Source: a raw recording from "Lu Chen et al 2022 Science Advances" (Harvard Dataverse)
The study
Six awake head-fixed mice on a wheel were imaged by miniscope and behaviour camera during air, von Frey filament or heat stimuli to the face, with whiskers intact or trimmed; the authors' code scores stimuli, whisking and wiping. This is one excerpt of one session, not chosen for what it shows, so it may be uneventful.

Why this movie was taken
It is the noxious heat, whiskers-intact session of C57 mouse c2h4. A halogen lamp heats the whisker pad for 4-5 s every 20-30 s; here it is on in frames 21-46 (121.7-126.7 s) and 120-145 (141.4-146.6 s). Large left: local dF/F of synapsin-GCaMP6f (neuronal calcium sensor) in layer 2/3 barrel cortex, one-photon, smoothed, broad background changes subtracted; black is each pixel's 30th percentile, white +7.9%. Vessel outlines there can come from motion or blood volume. Top right: raw fluorescence, half size. Bottom right: mouse camera, log contrast, nearly dark with lamp off; whisk cycles not resolved. 160 frames, 0.2 s each (mean of 4), 117.7-149.7 s; rigidly motion-corrected. Brain-camera sync is approximate, so sub-second lags are unreliable. Pixel size unknown.

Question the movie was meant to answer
Do barrel cortex calcium signals and the mouse's behaviour change around the heat stimuli, and if so, when and where in the field?

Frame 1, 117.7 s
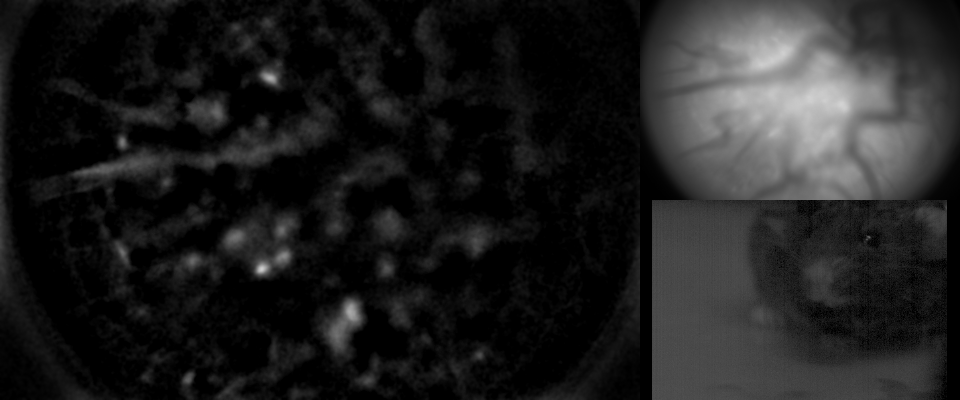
Layer 2/3 neurons of the barrel cortex receive whisker and facial input that trigeminal afferents carry through the brainstem and thalamus, mainly by way of layer 4. Pyramidal cells here typically fire sparsely, within circuits shaped by local inhibition, whisking and arousal. Spikes open voltage-gated calcium channels, and GCaMP6f reports the calcium rise, which outlasts the spikes by hundreds of milliseconds. The synapsin promoter labels neurons in general, so excitatory and inhibitory cells cannot be told apart, and one-photon light mixes somata with out-of-focus neuropil.

The lamp will warm the whisker pad, where heat-sensitive nociceptors (in other work, TRPV1-expressing fibres among them) should be recruited. The test is whether this changes cortical firing directly, or through whisking, wiping and arousal.

Four seconds before the first heating, the cortex is already active without a delivered stimulus. Small groups of probable neurons stand above their own baseline, including a loose cluster left of centre and a stronger patch below it, while most of the field is quiet. This looks like sparse ongoing activity. The long streak follows a surface vessel in the raw image, so it more likely reflects blood volume or motion than firing. The mouse is barely visible with the lamp off; one frame cannot show whether it is whisking.

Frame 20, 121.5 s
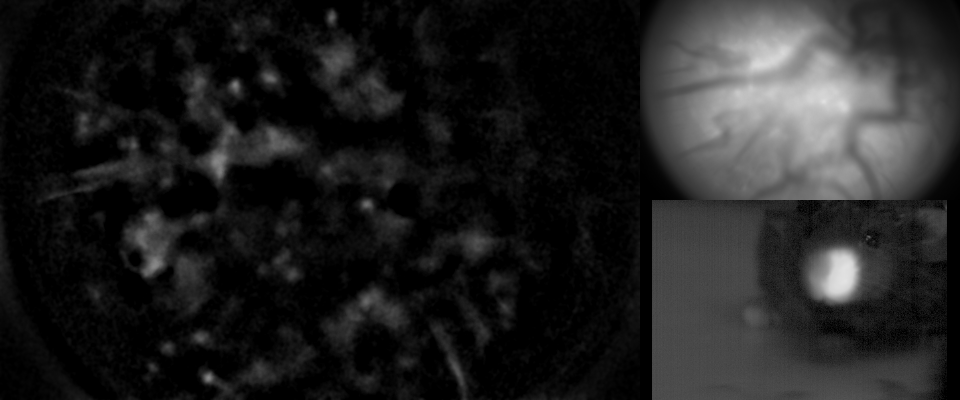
The cortical population has changed which neurons are active, and it did so before heat could be the cause. The clustered cells left of centre and the strong patch below them faded by more than half within two seconds. A new patch near the left edge, below the long vessel, was rising by about 119.9 s, almost two seconds before the lamp, followed from about 120.5 s by activity beside that vessel and in the upper centre. The patches are broad, so they probably mix several somata with neuropil. The rise is modest: less of the field is bright now than at the start.

A small movement may have contributed. At about 118.9-119.3 s the ear, a forepaw and the wheel shift briefly, without a wipe, and the mouse then stays almost still. Raw fluorescence also brightens across the whole field from about 119.5 s, as broad neuropil activity with rising arousal could produce, although a focus change or blood volume could too.

The lamp has just come on over the whisker pad. Skin must warm before heat-sensitive endings fire, so nociceptive drive has probably barely begun. Any later response must be judged against this already rising activity.

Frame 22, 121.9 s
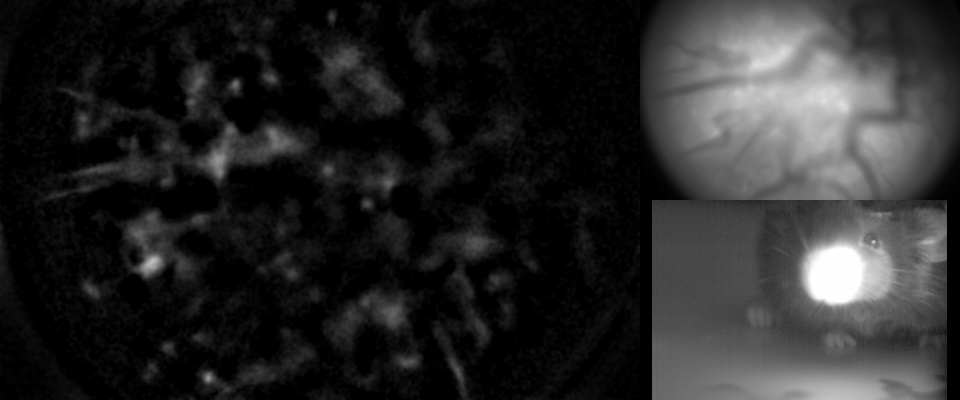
The lamp is now at strong output over the whisker pad, but the cortex shows no heat-locked surge. The activity that rose before the lamp has levelled off. The patch beside the long vessel persists, the upper-centre patch is about as bright or slightly weaker, and the patch near the left edge has faded in its upper part, leaving a compact bright spot at its lower edge. That spot may be a few neurons firing anew while their neighbours' GCaMP6f signal decays, although 0.4 s is too short to be sure.

This fits skin that is still warming. Conduction from face to brainstem should take only tens of milliseconds even in slow C fibres, so reaching nociceptor threshold is probably the limiting step. Raw fluorescence does not jump with the lamp, which argues against light leaking into the brain image.

Now lit, the mouse has its eye open, its whiskers extended and its forepaws down, so it is not yet wiping.

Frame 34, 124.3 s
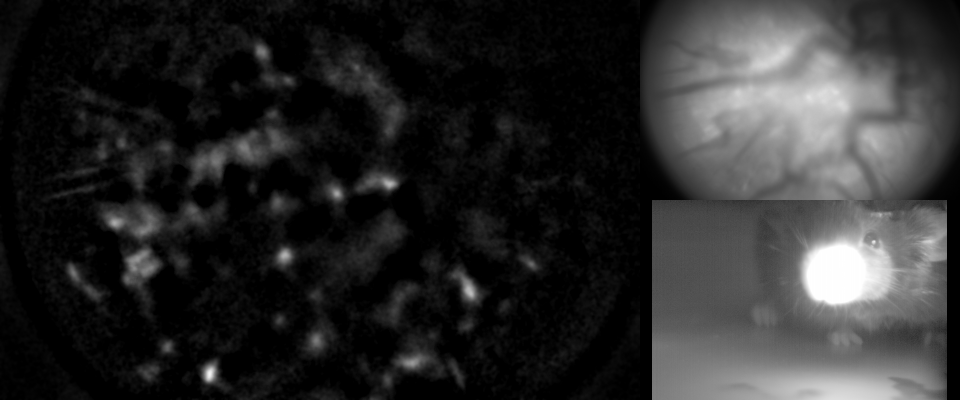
About 0.4-1 s into heating, cortical activity becomes concentrated in a few small, scattered groups of neurons. A compact spot right of centre, a pair near the left edge, and others toward the lower margin brighten quickly by 122.7 s, while several broad patches fade. The share of the field that is bright reaches about five times its level at lamp onset. Many spots are still present at 124.3 s, longer than GCaMP6f would glow after a brief burst, so these cells are probably firing repeatedly. A further spot strengthens below centre late in the interval.

This timing is compatible with warming skin recruiting nociceptors. The whiskers and paws hold still from about 122.1 to 123.1 s, so visible movement cannot explain the main rise, although fast whisking would not be resolved. The whiskers first shift at about 123.3 s, and a forepaw and the wheel move slightly at 123.7-124.3 s. No wipe is visible. Arousal or ongoing activity could still select these cells, and in other work layer 2/3 of the barrel field itself responded little to noxious heat on the whisker pad, unlike the neighbouring dysgranular zone [PMC9243138].

Raw fluorescence across the field dips slightly from 122.1 to 123.3 s, so the spots are not part of a general brightening. The elongated signal at lower right adjoins a vessel, so motion or blood volume may contribute there.

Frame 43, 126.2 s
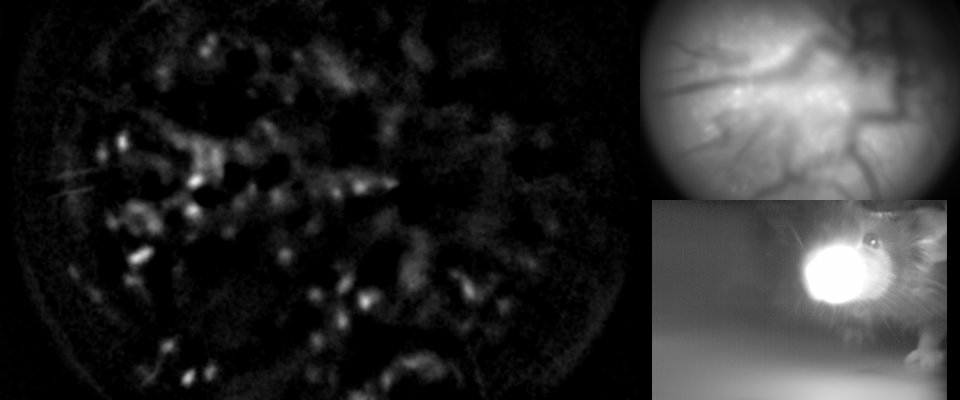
Late in the heating the mouse begins to step, and a partly different set of neurons becomes active. Its paws lift and blur by 125.1 s, with the wheel surface smearing beneath them, and by 125.8 s a paw is planted farther back, beneath the body. Neither paw reaches the face, so this is stepping or bracing rather than wiping. It could be an attempt to escape the heat, or spontaneous movement.

In the cortex, a pair of spots near the left edge and a compact spot in the cluster below them rise between 124.3 and 124.9 s, after the small paw shift but before the clear stepping, and largely persist. A small group below centre emerges around 125.5 s and strengthens, while the spot right of centre and several earlier patches fade. This is turnover among sparse ensembles.

A broader change accompanies it: raw fluorescence climbs across the whole field, by about a tenth between 123.3 and 126.2 s. The local signal has broad changes removed, so its patchiness cannot exclude a field-wide rise in neuropil calcium. In other work, locomotion raises calcium in somatosensory pyramidal cells [PMC7556878]. Sustained heat, movement and arousal now overlap, and a shift of the brain or its focus could also add to the brightening.

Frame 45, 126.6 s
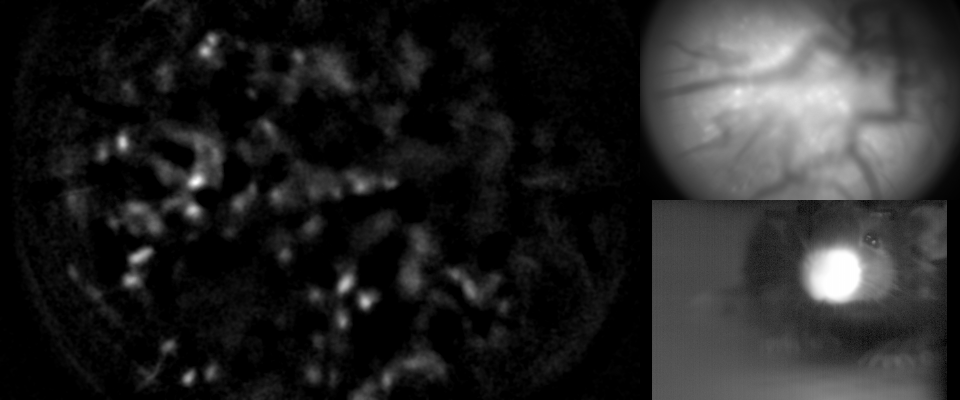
The heating is ending, but the cortical ensemble recruited late in the stimulus stays active. The lamp dims over these 0.4 s, while the pairs near the left edge, the cluster beside them and the group below centre largely persist. Activity still shifts within these groups: the lower member of one left pair and the upper spot of the group below centre brighten, while the latter's neighbour weakens slightly.

This persistence does not yet show a response outlasting the heat. Warm skin cools more slowly than the lamp fades, so nociceptors may still be firing, and GCaMP6f remains bright for a while after spikes stop. The small brightenings suggest some new firing, possibly linked to movement.

The mouse's visible forepaw moves back, then appears low with its toes spread, consistent with continued stepping; no wipe is visible, though the dim light limits this. The field's rim fades somewhat while the compact spots remain, which supports calcium rather than brain motion as their source.

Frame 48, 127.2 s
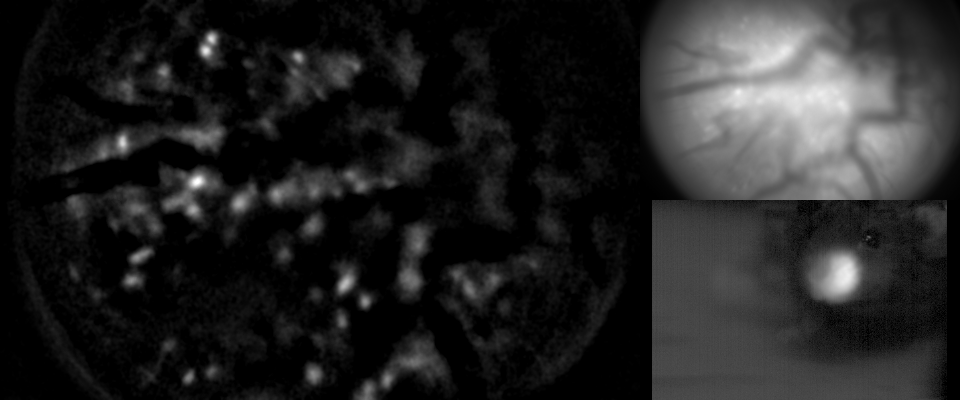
The mouse moves from single steps into sustained stepping, and the surface vessels dominate the change in the brain signal while the sparse ensemble mostly persists. From 126.8 s, and more strongly by 127.0 s, the long vessel, a branch above it and vessels at lower right darken relative to the tissue beside them. Blood vessels dilating, so that haemoglobin absorbs more light, would do this: in other work locomotion drives dilation of cortical arteries [PMC7556878], and the first steps came about two seconds earlier. Brain motion is as good an explanation, because parts of the field shift slightly against each other and the image sharpens at the same time. The bands brightening along the long vessel are therefore poor evidence of firing, since local background subtraction can exaggerate them.

Away from vessels, the upper spot below centre persists while its two companions weaken, the lower left pair dims, and a spot near the lower margin brightens. The ensemble is beginning to turn over rather than shutting off with the heat.

A forepaw moves away from its low position, and a pale, blurred limb swings beside the body as the lamp's glow fades. No wipe is visible, though darkness could hide one.

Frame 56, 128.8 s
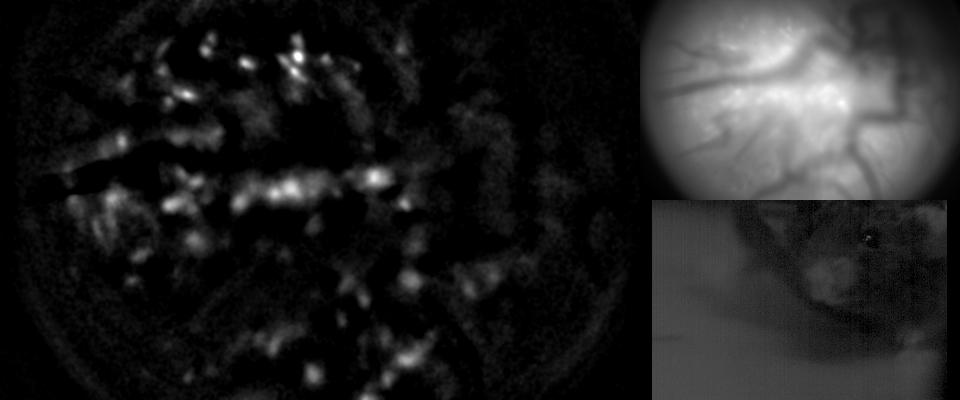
About one to two seconds after the lamp began fading, the cortex recruits a partly new ensemble while the mouse keeps running or stepping. Compact groups in the upper centre strengthen progressively from 127.8 s and are brightest at 128.8 s, joined by small spots to their left. A spot at the right end of the band below the long vessel appears by 128.4-128.6 s. Meanwhile the cluster left of centre and the group below centre dim, so local activity is redistributed rather than simply decaying. GCaMP6f decay cannot explain newly rising spots, so those neurons are probably firing anew.

Movement is the likeliest shared influence: low paws come and go, the wheel surface smears, and the dark outline beside the head, which has been there since the start, sweeps back and forth with a pale tip. That outline is probably the mouse's far flank and hind limb behind the head, not a forelimb raised to the face, so there is no sign of a wipe. Cooling skin may still contribute.

Raw fluorescence stays raised across the field, and the long vessel remains darker against its surroundings than before stepping, so the vessel-side band is less certain as firing.

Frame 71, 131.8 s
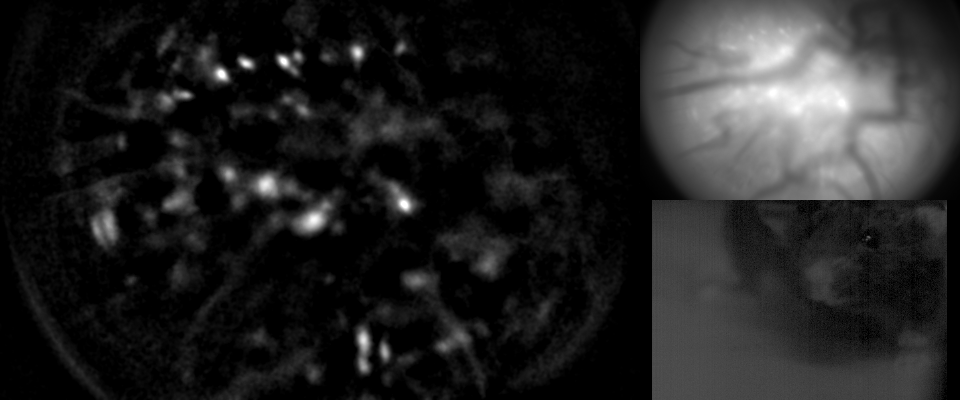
Two to five seconds after the lamp fades, barrel cortex neurons keep handing activity from one small group to another while the mouse goes on stepping. The spot at the right end of the band below the long vessel fades while its neighbour below and to the right rises from 129.4 s, stays strong through 130.8 s and then weakens slightly. A patch below the band grows steadily from about 130.2 s, and the pairs near the left edge and lower margin strengthen by 130.8 s. The upper-centre group persists and gains two members. Such slow rises suggest repeated firing that builds up calcium, not GCaMP6f decay.

Raw fluorescence across the whole field is still more than a tenth above its level before heating, so the patchy local signal probably rides on a broad rise, perhaps neuropil activity during locomotion, which background subtraction hides. Its persistence with the lamp off makes direct heat drive less likely as the cause.

The low paws come and go, and the dark flank and limb behind the head swing with the stride, a pale tip showing at 130.8 and 131.4 s. This is stepping rather than a wipe. With the skin presumably cooling, movement, whisking or arousal are plausible drivers, but ongoing activity would look similar.

By 131.8 s vessel branches brighten, so falling blood volume or brain motion probably contributes there.

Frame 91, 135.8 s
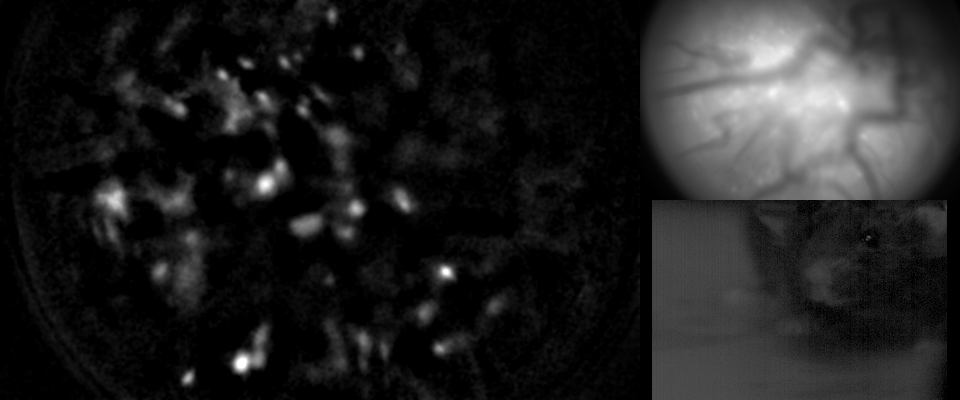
Five to nine seconds after the lamp faded, the cortex is still passing activity between small groups of neurons, and more of the field is bright than at any time before the first heating. The upper-centre row fades, as does the large patch below the band, the latter over about 2-3 s. That is slow for GCaMP6f decay alone, so firing there probably tapers rather than stops. Spots just to its right rise from about 133 s onward. Near the lower margin, a spot appears at 132.4 s, is strong by 133.2 s and then weakens, while its neighbour builds to its brightest at 135.8 s. One compact spot left of centre stays bright throughout, so it is probably still firing.

The mouse keeps stepping throughout: paws and the wheel surface keep shifting, a limb appears below the snout at 134.4 s, blurs at 135.2 s, and a pale paw lies there at 135.8 s, without reaching the face. The raised activity has therefore outlasted the lamp for as long as the stepping has, so movement, whisking or arousal explain it more readily than lingering heat, though one trial cannot exclude an after-effect. The vessel-branch signals at lower right mostly fade, supporting their vascular or motion origin.

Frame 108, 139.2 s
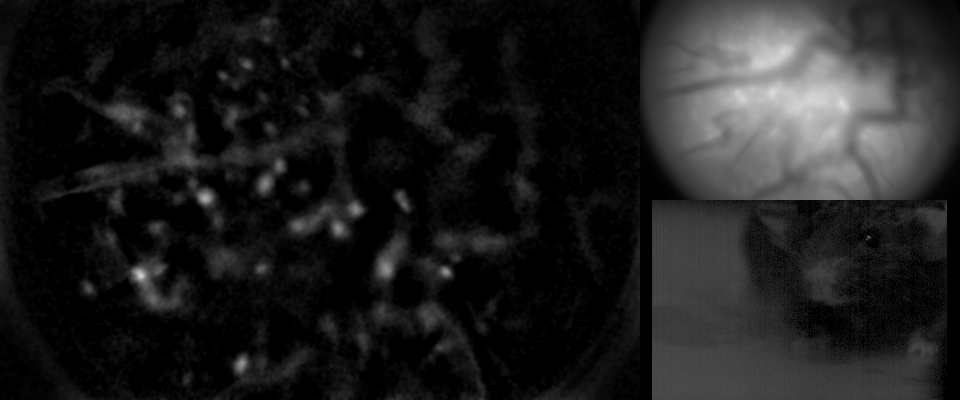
The mouse stops stepping, and cortical activity dims over the next two seconds while still passing between cells. From about 136.8 s the forepaws, wheel, snout and whiskers stay in place through 139.2 s, unlike the earlier coming and going. The bright share of the field falls to about a quarter, and raw fluorescence sinks across the whole field, so local and broad signals both decline with locomotion.

At the left, a broad patch resolves into a trio at 137.0 s, then only its right member remains strong. Below it, one spot peaks at about 136.8 s and fades as its neighbour rises, brightest at about 138.2-138.4 s. The long-lived spot left of centre dims gradually, so firing there probably tapers. A new group right of centre appears by 138.6 s, so recruitment continues without heat or stepping.

From 138.0 s, the long vessel and the lower-right vessel brighten, strongest at 139.2 s. This fits blood volume falling after locomotion. The image also softens slightly as the mouse halts, so brain motion or a focus shift probably contributes and also dulls the spots. The decline is therefore compatible with lower arousal but does not prove it.

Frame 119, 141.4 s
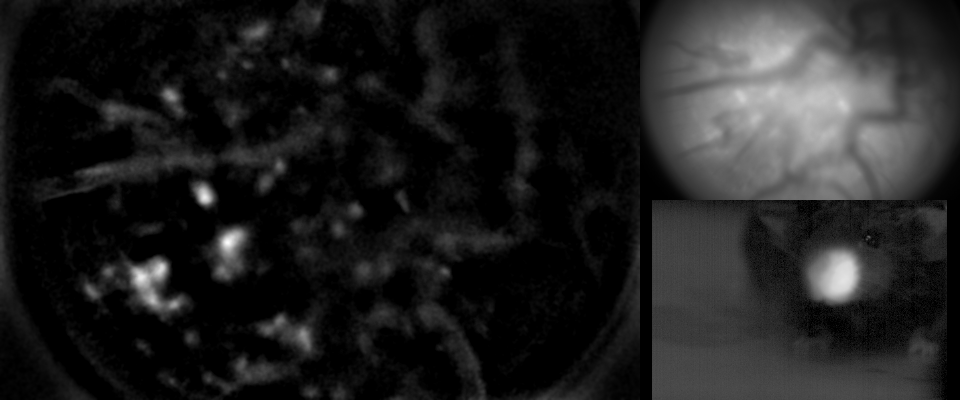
The cortex launches one of its strongest rises so far almost two seconds before the second heating, while the mouse stands still. By 139.6 s the right member of the earlier trio, a compact spot just below the long vessel, brightens sharply together with a broad patch beneath it, and the cluster near the left edge spreads into several bright members. A fourth group, toward the lower margin, follows by 140.6 s. Meanwhile the long-lived spot left of centre keeps fading, as do groups at and right of centre, so recruitment shifts leftward rather than rising everywhere. Raw fluorescence across the field continues to fall, which supports local firing over a general brightening.

The lamp appears only at 141.4 s, too late to be the cause even with loose sync. Paws, wheel, snout and whiskers show no detectable shift, although that would miss very fine, fast whisking. In other work, quiet wakefulness brings larger, slower fluctuations in layer 2/3 of barrel cortex, which active whisking suppresses [PMC6331430]; that could explain this grouped rise, and a cue before the lamp is also possible. The vessel bands change little, which favours calcium. Any second heat response must exceed this high starting activity.

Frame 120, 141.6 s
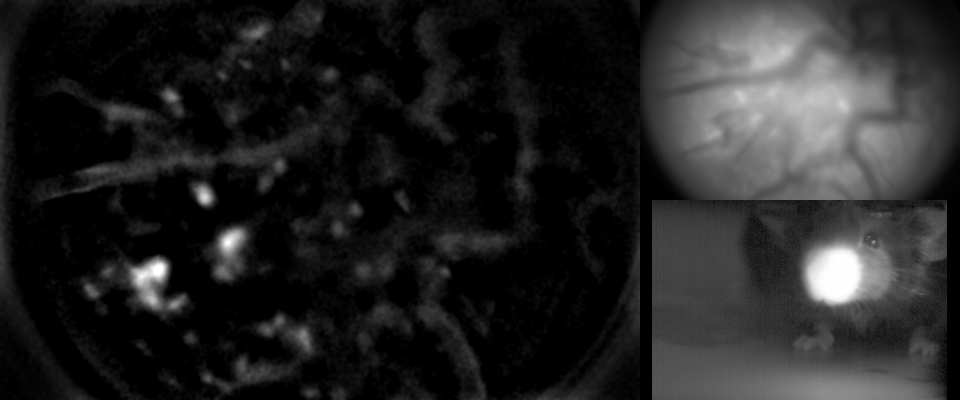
The second heating reaches strong output over the whisker pad while the cortex recruits no clear new group. The neurons that became active before the lamp still dominate, but not all in the same way. A core member of the cluster near the left edge is still strengthening steeply, a rise that began by about 141.2 s, before the lamp. The compact spot below the long vessel and the group toward the lower margin are already fading, and the patch left of centre holds. The pre-lamp ensemble is thus turning over as the heat starts. As in the first trial, the skin has probably barely begun to warm, so little nociceptor drive is expected yet.

Both heatings have now begun on rising or recently risen activity, but the first on a weak rise and the second on a strong one; two trials cannot tell anticipation from coincidence.

The light shows the mouse with its eye open, its whiskers spread and both forepaws down, which supports the earlier reading that it was standing still. It is not wiping, though whisking remains unresolved.

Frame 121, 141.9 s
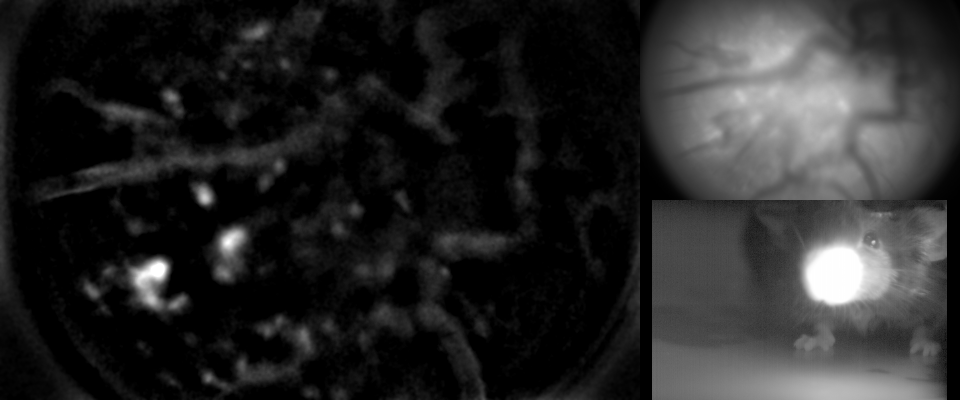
Half a second into the second heating, parts of the pre-lamp ensemble are declining and no heat-recruited group has clearly replaced it. The group toward the lower margin dims most, the compact spot below the long vessel dims further, and the fringe of the left cluster weakens slightly. The core of the left cluster and the patch left of centre stay bright. This uneven loss suggests that firing has slowed in some groups while others keep firing or still carry residual calcium. The lamp is brighter, but the skin has probably had little time to warm. In the first trial, the sparse rise came about 0.4-1 s after onset, so a comparable response would only now be due.

The long vessel and those at lower right brighten modestly, compatible with slightly lower blood volume or slight brain motion rather than firing. The spots stay sharp, so a large focus shift is unlikely.

The mouse keeps both forepaws planted and its eye open, so neither withdrawal nor wiping has begun. A whisker now visible above the lamp glow may simply be better lit.

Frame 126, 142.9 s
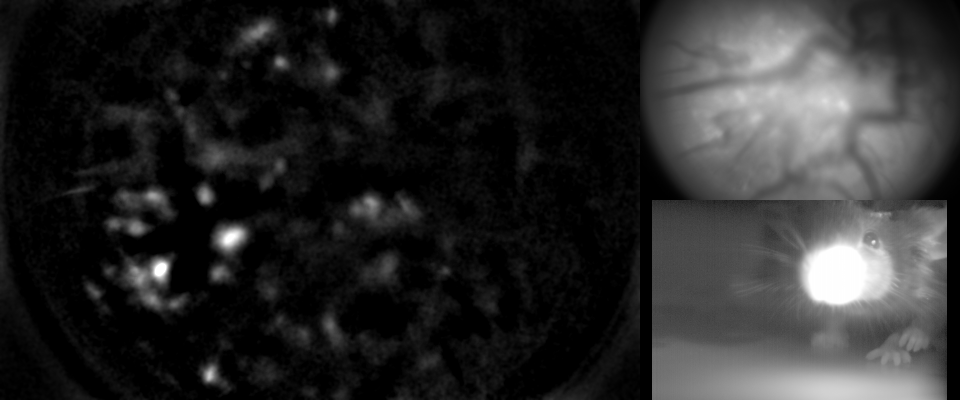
About 0.5-1.3 s into the second heating, the cortex recruits new groups of neurons, and the mouse begins to move at almost the same time. Between the long vessel and the left cluster, two groups rise from about 142.1 s and are strong by 142.5 s; a group right of centre follows from 142.5 s and is still growing at 142.9 s, as are spots in the upper centre and one at the lower margin. The patch left of centre and the left cluster's core stay bright, so new recruitment overlays the pre-lamp ensemble.

The delay resembles the first trial's, and activity again includes the left edge and right of centre, as warming-driven input could produce. But whiskers shift from about 142.3 s and fan out ahead of the snout by 142.7 s under steady lamp light, so whisker reafference or arousal could contribute equally here. The forepaws blur at 142.5 s; one then lands forward with toes spread, indicating stepping, not wiping.

Raw fluorescence starts to climb across the field and the vessels' brightness fades from about 142.5 s, the latter compatible with rising blood volume or brain motion. The compact spots stand out above these broad changes, favouring calcium there.

